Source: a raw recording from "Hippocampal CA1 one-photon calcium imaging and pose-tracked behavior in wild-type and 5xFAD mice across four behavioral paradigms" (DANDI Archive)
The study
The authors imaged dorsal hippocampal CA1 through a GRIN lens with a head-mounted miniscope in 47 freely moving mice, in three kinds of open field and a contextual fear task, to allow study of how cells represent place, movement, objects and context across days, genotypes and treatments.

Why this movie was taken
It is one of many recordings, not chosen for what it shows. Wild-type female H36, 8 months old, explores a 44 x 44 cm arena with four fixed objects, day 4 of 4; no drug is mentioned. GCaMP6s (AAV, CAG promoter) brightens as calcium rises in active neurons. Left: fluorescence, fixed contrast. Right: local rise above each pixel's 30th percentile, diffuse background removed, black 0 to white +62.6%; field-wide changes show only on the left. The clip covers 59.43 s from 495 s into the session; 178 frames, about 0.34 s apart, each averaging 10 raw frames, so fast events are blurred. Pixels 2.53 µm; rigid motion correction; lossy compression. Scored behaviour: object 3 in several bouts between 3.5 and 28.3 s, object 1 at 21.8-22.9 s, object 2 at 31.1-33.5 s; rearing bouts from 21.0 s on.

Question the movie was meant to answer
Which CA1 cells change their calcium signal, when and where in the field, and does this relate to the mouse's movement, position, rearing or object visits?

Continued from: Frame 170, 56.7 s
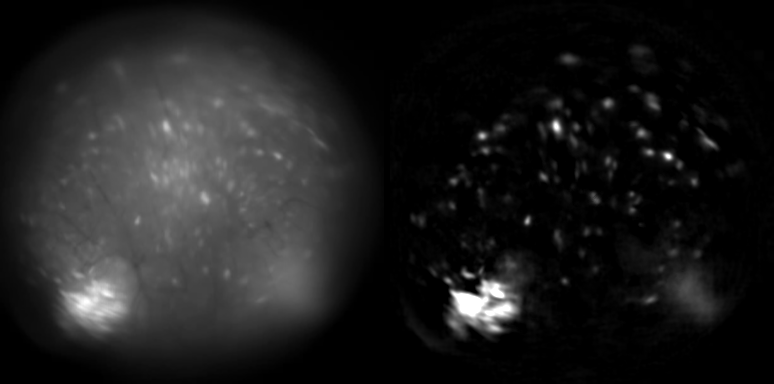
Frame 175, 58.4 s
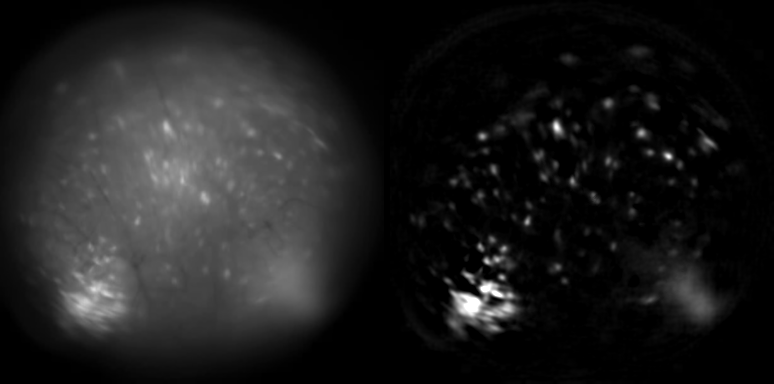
CA1's edge event keeps declining while a separate group of small cells lights up between it and the centre. The patch loses raw brightness and thins into distinct lobes, so clearance now outpaces calcium entry in most of it. A rounded haze on its inner side is strongest around 57.1 s and fades by 58.4 s. Beside it, soma-sized spots appear at 57.4 s and sharpen into a cluster by 58.1-58.4 s, in raw fluorescence too. That suggests neighbouring neurons bursting as the main event wanes. Their discreteness favours neurons over a single astrocyte, and recruitment on the inner flank fits a slow front, but their order does not show that the patch drove them.

Spots in the central cluster also strengthen from 57.4 s. The opposite edge glow keeps strengthening rather than levelling off, so one slow event grows while the other wanes. The lens rim becomes more distinct from 57.4 s, so a slight focal shift may explain part of this near-simultaneous onset. The cell above the centre stays bright, probably through repeated bursts. No object visit is scored. Rearing is scored at 56.1-58.0 s, so the new spots could relate to posture or place, but both slow events began earlier.

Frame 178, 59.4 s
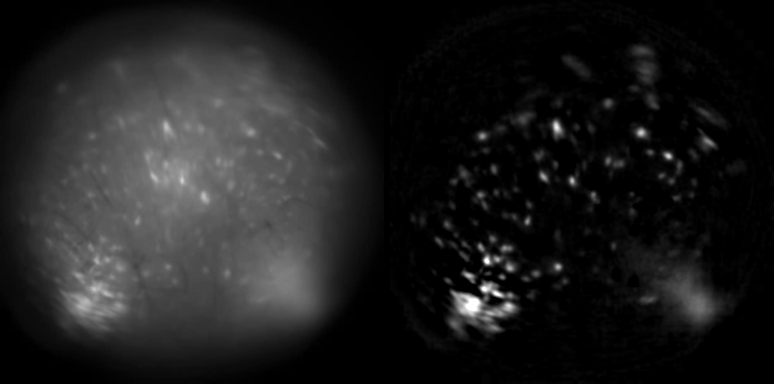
CA1 keeps recruiting cells beside the waning edge event as the clip ends. The cluster on the patch's inner side adds two spots toward the centre by 59.4 s, while a cell beyond them, already weakly active, brightens by 59.1 s. That favours neighbouring neurons firing at slightly different times, but the brighter cell leads the spots between, so there is no simple outward wave from the patch at this last step. The patch itself keeps its lobes and dims only a little more, so some cells are probably still firing.

The opposite edge glow continues to strengthen and reaches further inward by 59.4 s, in raw fluorescence too. Its lack of somata suggests neuropil or out-of-focus cells, though a slow astrocytic contribution is possible. It remains high at the end, about 20 s after it first appeared, so this slow event is not over. Two cells in the centre also brighten, whereas elongated shapes appearing together near the upper rim and outside the cluster may reflect tissue shift.

No object visit is scored, but rearing is scored from 58.3 s and speed rises to about 4 cm/s, so place, movement and rearing stay unseparated for the newest cells.

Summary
CA1 neurons fire sparsely. Bursts let calcium in, GCaMP6s brightens, and the signal fades over seconds, so changing sets of bright cells trace recent firing. Throughout the minute, mostly single somata switched on and off at different times. Some burst again, such as the round cell that rose at 37.9 s and jumped back up at 44.0 s.

Slower local events were superimposed on this turnover. A central patch grew from about 5 s and decayed by 11.8 s, and a dense central cluster peaked at 43.3-43.6 s. A diffuse glow crept along the lower rim from about 15 to 27 s. One edge patch built from 37 s and peaked near 40 s. A glow appeared at the adjacent rim at 38.6 s, travelled about 200 µm along the edge at 10-12 µm/s and was still growing at 59.4 s. A late patch started by 47.0 s, probably continuing a faint rim glow visible from about 36 s. It grew until about 54-55 s, to about 126 µm across at half height, while its centre moved inward at about 7 µm/s, then broke into lobes. Clustered neurons and their processes, recruited slowly in turn, are the likeliest source, but astrocytes remain possible.

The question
The movie answers partly. It shows which cells and patches change, and where. Scattered somata across the field turn over (0.0, 23.8 s), a central cluster flares (42.6 s), and edge events brighten, drift and fade (23.8, 42.6, 53.1, 59.4 s), also in raw fluorescence.

It does not show what drives them. Across the clip, the number of active spots followed neither the scored speed nor rearing, which does not exclude tuning of single cells. Some onsets overlap visits or rearing, such as the cells at 22.2-23.8 s. However, recruitment after object 2 grew once contact ended. The two large edge patches began with no object visit or rearing scored, and the late one stayed large while the mouse was almost still, so contact and running cannot explain it. The mouse's track is not shown, and each coincidence occurs once.

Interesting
1. The edge events resemble aberrant calcium micro-waves reported in CA1 after AAV-GCaMP expression: 200-300 µm across, 5-25 µm/s, plateau-like [PMC11265795]. Here the late patch is about 250 µm across at its 15% contour and travels within that speed range. In the same mouse a day earlier, barely moving, an edge patch recurred at the site of the 40 s patch and a rim glow at the start of the 38.6 s glow's path, while clips from four other wild-type mice showed no local rise above about a tenth of the area. This favours an animal-specific, recurring process over place or object coding (moderately sure). The promoter differs, synapsin there and CAG here, so astrocytes are not excluded. Test: map recurrence through whole sessions, compare virus doses, and use neuron- or astrocyte-restricted GCaMP with electrical recording.

2. The late patch began about 120 µm toward the rim from the mesh's centre, then spread into the mesh's site, where its lobes partly match the mesh. The mesh may be the tail of an earlier wave (low to moderate confidence). Test: inspect the seconds before the clip.

3. A few neurons stayed bright for many seconds, including the cell above the centre from 25.2 to beyond 31.6 s, brightest while the mouse ran at about 10 cm/s. This could reflect a place field, interneuron firing or slow indicator clearance (unsure). Test: align deconvolved activity with position and speed across days, then identify cell type.

